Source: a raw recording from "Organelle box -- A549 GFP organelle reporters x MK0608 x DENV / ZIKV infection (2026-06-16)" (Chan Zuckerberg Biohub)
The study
Live human A549 lung adenocarcinoma cells carrying one GFP organelle marker and one mCherry virus reporter are filmed with or without dengue or Zika virus, in DMSO or MK-0608, an inhibitor of viral genome replication.

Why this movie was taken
It is one of 9 fields of well B6, uninfected with 30 uM MK-0608, a drug-only control for the Zika wells; the other G3BP1 wells are uninfected with DMSO, and Zika with DMSO or MK-0608. Nobody chose it for what it shows. Top left: GFP-G3BP1 (stress granule marker), maximum projection that may not span the whole cell depth. Top right: label-free phase, one plane. Bottom left: mCherry pAL17, a Zika translocation sensor; from general knowledge, such sensors are anchored in the endoplasmic reticulum and enter the nucleus when cut by viral protease. Bottom right: merge, GFP green, mCherry magenta. Spinning-disk confocal, 0.353 µm per pixel; 4 frames, 0, 6, 12 and 18 h after the first. Fluorescence is reduced in size, gamma 0.7, fixed contrast, and may saturate. No bleaching, drift or focus correction. Cells can move, divide or detach unseen between frames.

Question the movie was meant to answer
Without virus but with MK-0608, do the distributions of G3BP1 and the sensor, and the cells themselves, change over 18 h, and if so how?

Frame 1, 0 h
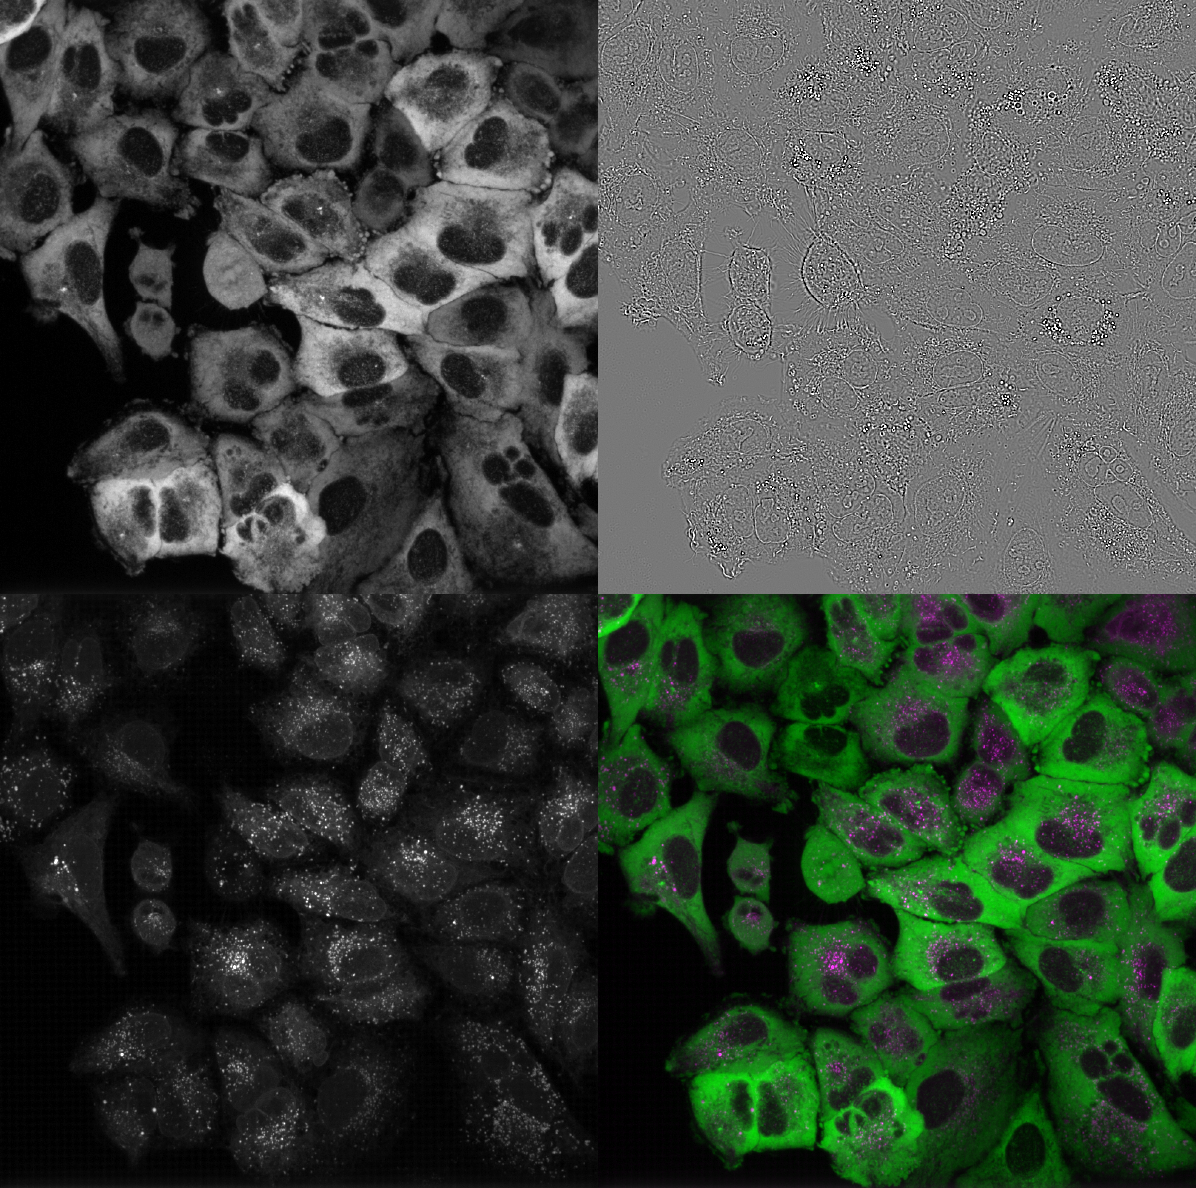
This epithelial sheet of A549 cells has a free edge, gaps inside it and no virus, so any change must come from MK-0608, imaging or ordinary culture life. G3BP1 is an RNA-binding protein that is normally dispersed in the cytosol; when translation initiation stalls, it condenses with untranslated mRNA into stress granules. The sensor should stay on ER membranes unless Zika protease cuts it, as in a published ER-anchored flavivirus reporter [PMC9640912]. MK-0608 is an adenosine analogue that stops viral RNA polymerase, so the test is whether it disturbs host cells by itself.

At the start the cells look largely unstressed. G3BP1 fills the cytoplasm smoothly and is kept out of nuclei, with only isolated bright specks in a few cells; its level varies between neighbours, probably through unequal expression. The sensor faintly outlines nuclear envelopes, consistent with ER, but much of it sits in perinuclear puncta, possibly lysosomes or aggregates. Nuclei show only a faint, even sensor haze, typically no brighter than the cytoplasm beside them, so there is no protease-like accumulation.

The cells are cycling: a rounded cell in the gap, held by fine fibres, has G3BP1 without nuclear exclusion and is probably in mitosis; it is G3BP1-bright but almost lacks sensor, which marks it out from its neighbours. Two small, joined cells look like new daughters. Several cells carry lobed or multiple nuclei, suggesting earlier faulty divisions, but one frame cannot attribute these to the drug.

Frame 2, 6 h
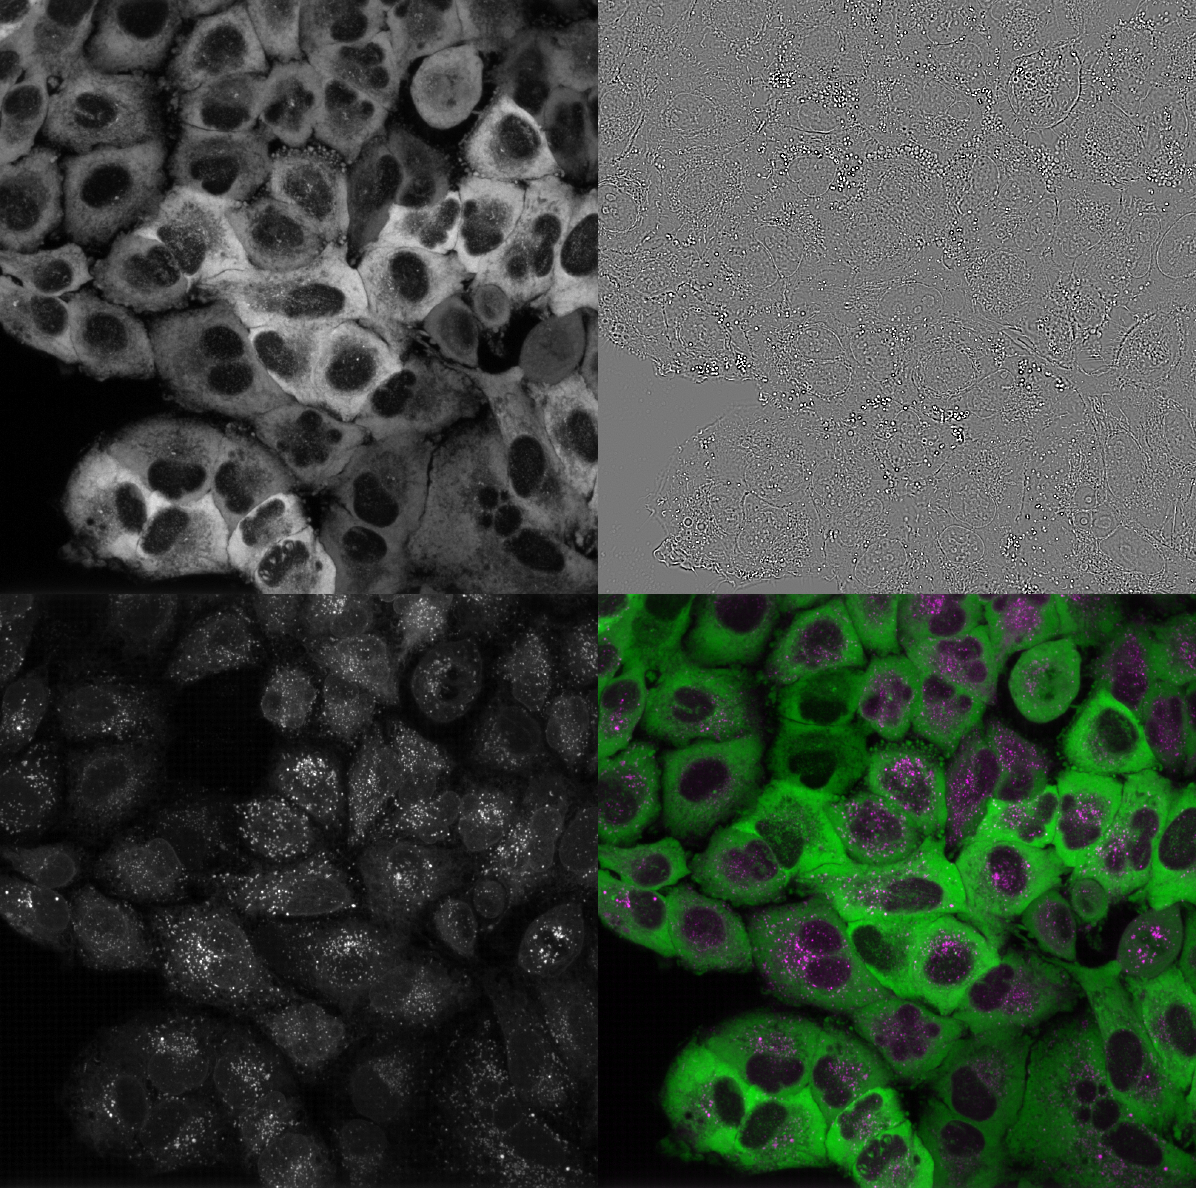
The uninfected sheet keeps moving and cycling under MK-0608, with no sign of a stress response. The cell rounded at 0 h has probably divided: its unusual combination of high G3BP1 and very little sensor now appears in two flattened cells with ordinary nuclei, one where the gap was and one further into the sheet. The second lies against a G3BP1-bright, sensor-rich cell that matches one already there at 0 h, so those two bright neighbours are probably not sisters. Six hours unseen prevent proof. Spreading has filled the interior gap, and cell-free area falls from about 23 to 16% of the field, while the cells at the lower edge form a smoother, more cohesive front.

Two other cells have rounded up, and the upper one has G3BP1 throughout its interior and a central zone without sensor, probably its chromosomes, so it is likely in mitosis.

G3BP1 remains dispersed and excluded from interphase nuclei, with no new field of granules, so translation has probably not stalled broadly. In one bright cell at the lower edge, G3BP1 blobs lie over the nucleus; these could be cytoplasmic folds or overlying blebs, and they do not resemble a cytoplasmic granule response. The sensor remains mostly perinuclear and punctate, as expected without viral protease. A large cell near the lower edge keeps its cluster of unequal nuclei, so that abnormality is compatible with survival and was already present at 0 h.

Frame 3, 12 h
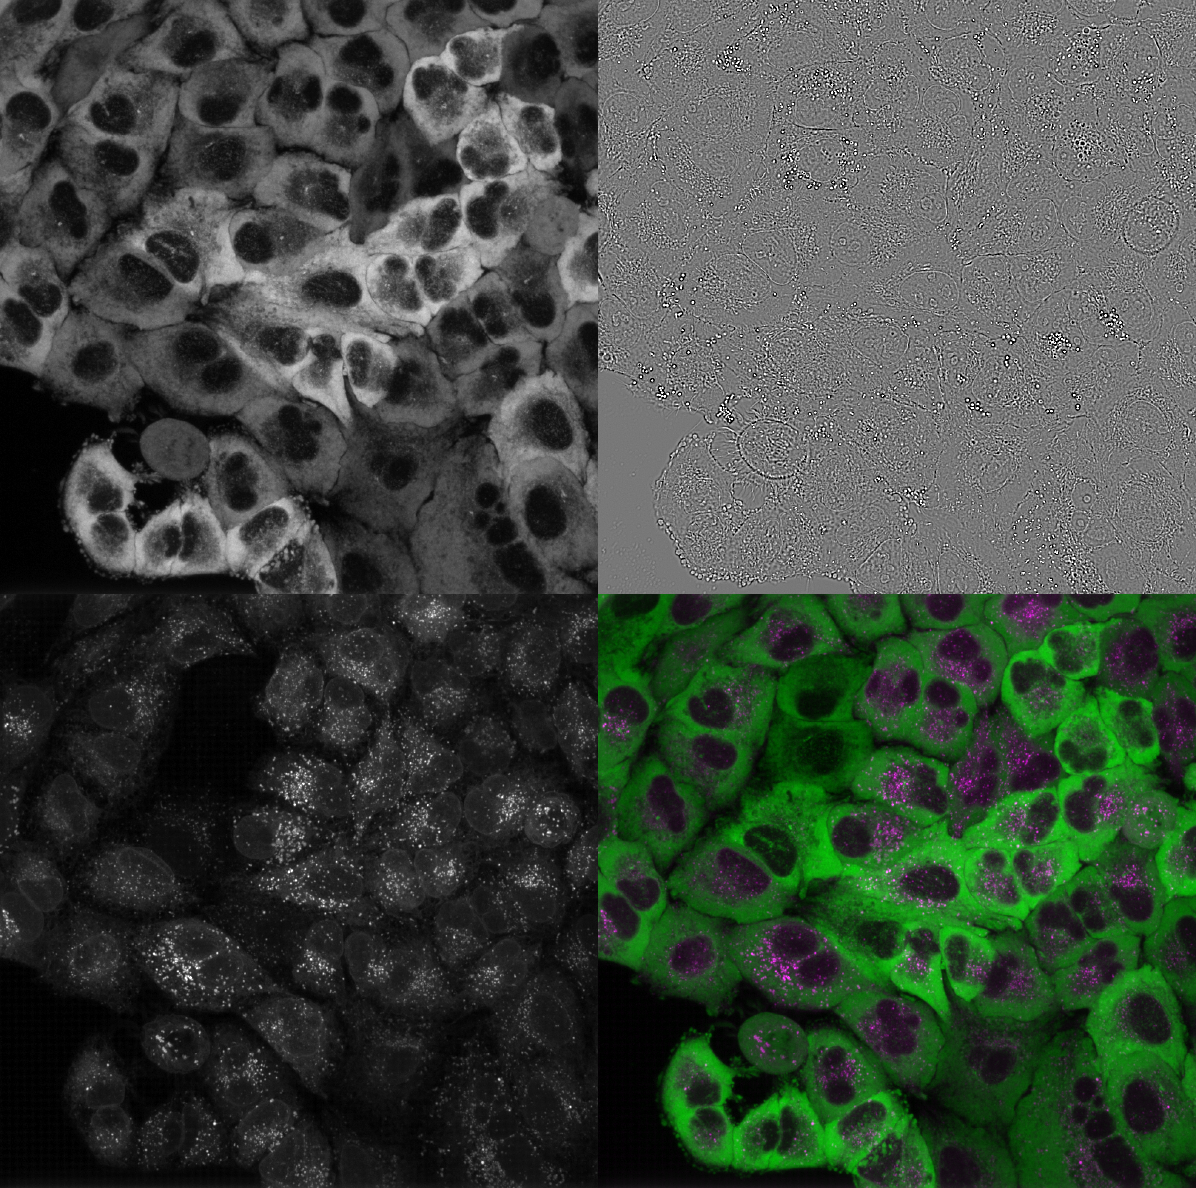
The uninfected cells keep dividing under MK-0608. Neither cell rounded at 6 h is still rounded at its old site. Where the upper one lay beside another G3BP1-bright cell there are now four bright cells, as expected if both divided. In the lower-left cluster, two large G3BP1-bright cells have been replaced by two pairs of small, equally bright cells, most likely their daughters. In mid-sheet, a pair of small, bright, sensor-positive cells has replaced the bright sensor-rich cell, again probably by division. Six hours unseen make all these lineages uncertain.

Two cells are now rounded, with G3BP1 throughout and no clear nucleus. Around the one beside the lower-left cluster, phase shows fine fibres radiating to its surroundings, consistent with mitotic retraction fibres; its rounding and its neighbours' contraction probably opened the new gap there. The other lies in the right of the sheet.

Many of the small cells have indented nuclei, perhaps still reshaping after mitosis, although lobed nuclei were common from the start. The cell with a cluster of unequal nuclei keeps it.

G3BP1 stays dispersed. The beads along some cell margins are probably surface blebs or protrusions rather than stress granules, since phase shows them too. The sensor remains perinuclear and on nuclear envelopes, with no accumulation in nuclei, and its weakly expressing patch persists, so cell-to-cell differences in expression are stable.

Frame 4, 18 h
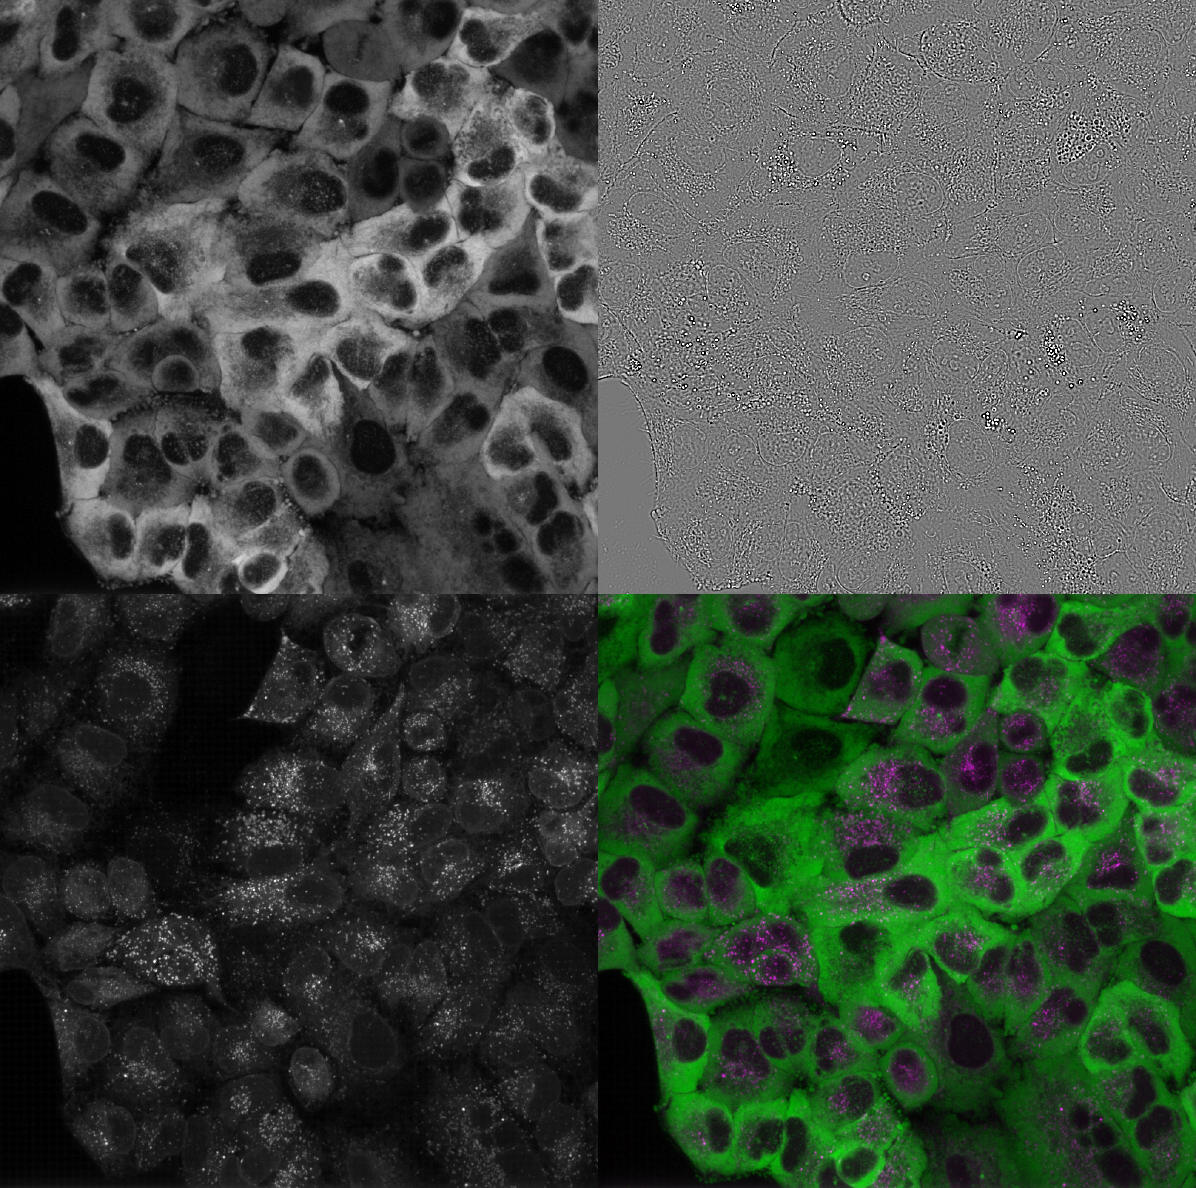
After 18 h in MK-0608, the uninfected cells still divide and spread, with no sign of a lasting mitotic block. The two cells rounded at 12 h, one beside the gap and one in the right of the sheet, are gone as rounded cells. The gap has closed, and where the first stood lie two flattened cells of similar G3BP1 and sensor level, probably its daughters; those of the other cannot be assigned. A G3BP1-bright cell now stretches along the free edge. Toward the lower right, two large cells have given way to two pairs, most likely daughters, and a small, evenly matched pair has replaced a G3BP1-poor cell higher in the sheet. Another cell near the top is now rounded, with G3BP1 throughout its interior, and is probably in mitosis.

A cell that carried a many-lobed nucleus from 0 to 12 h is gone, and two small cells with smooth nuclei and strong sensor lie at its place. They may be its daughters, in which case a lobed nucleus need not prevent division. Indented nuclei persist in some cells present at 12 h, so post-mitotic reshaping may not fully explain them. The cell with unequal nuclei also survives.

G3BP1 remains dispersed, without widespread granules, and the sensor stays perinuclear without accumulating in nuclei. This field therefore shows neither a sustained stress-granule response nor protease-like sensor release; judging subtler drug effects needs counts against the DMSO wells.

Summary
A549 cells keep G3BP1 dispersed in the cytosol while translation runs, and hold the uncleaved sensor on ER membranes. Without virus, MK-0608 has no viral polymerase to block, so this field tests its host effects.

At 0 h the cells form a loose sheet with gaps, dispersed G3BP1, and sensor in perinuclear puncta and faintly around nuclei. By 6 h they have spread into much of the open space, the rounded cell of 0 h has probably yielded two flattened daughters sharing its rare high-G3BP1, low-sensor signature, and two others have rounded. By 12 h small, equally bright pairs have replaced larger cells, most likely after division, two new cells are rounded, and rounding and contraction open a gap in the lower-left cluster. By 18 h that gap has closed, a cell stretches along the free edge, more pairs have appeared and another cell is rounded. Cell-free area falls from about 23 to 12% of the field, and cells are often smaller, probably through division and migration, although movement of the field could contribute. The marker distributions barely change.

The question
Largely answered for the markers. In all four frames G3BP1 stays diffuse and largely outside interphase nuclei: compact specks number 29, 20, 16 and 17, much as in two uninfected DMSO fields (22 to 46), whereas a Zika field in DMSO rises from 19 to 239. Sensor in nuclei stays equal to that beside them (median ratio 1.0 throughout, near 1 in DMSO), against 3.6 at 18 h in the Zika field. Neither marker is therefore lastingly redistributed, although brief stress granules could form and dissolve within six hours. The cells do change: they spread, probably divide and crowd together, so MK-0608 does not prevent growth here. The two DMSO fields also fill in, show rounded cells and carry many lobed or multiple nuclei from 0 h, so none of these is specific to the drug. Whether it slows division, causes some death or makes abnormal nuclei more frequent remains open, because these are a few fields from one well each and cells could detach unseen.

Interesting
1. The large lower-right cell keeps a cluster of unequal nuclei throughout, suggesting an earlier failed or unequal chromosome segregation followed by arrest. Persistence is fairly certain; the cause and arrest are guesses. By contrast, a cell with a many-lobed nucleus seems to give two smaller cells between 12 and 18 h. Filming with labelled histones, plus p21 and EdU staining, would test both, with DMSO for comparison.

2. At 18 h a small rounded body, with G3BP1 and what may be its own nucleus, lies within the outline of the sensor-rich cell left of centre, probably the one that carried two nuclei from 0 h. At 0 h a bright cell at the lower edge already had G3BP1 crescents around small nucleus-like pockets, so such figures may not be new. These could be cells engulfed by a neighbour (entosis, which can follow mitosis in some adherent cancer lines [PMC5505699]) or simply cells lying on top, which a projection cannot separate. Confidence is low; z-stacks with a membrane dye and LAMP1 would decide.

3. At 12 and 18 h one upper-right cell is packed with large phase-visible vesicles, and at 18 h its G3BP1 is mottled, as if vesicles exclude it. Similar large vesicles were already in a G3BP1-bright cell in that region at 0 h and in the rounded bright cell there at 6 h, so they did not arise late and may have been inherited. They could be lipid droplets, lamellar bodies (A549 cells resemble alveolar type II cells) or vacuoles. The vesicles are fairly certain, their identity and the lineage are not; BODIPY and LAMP1 staining, with DMSO counts, would test identity and drug dependence.

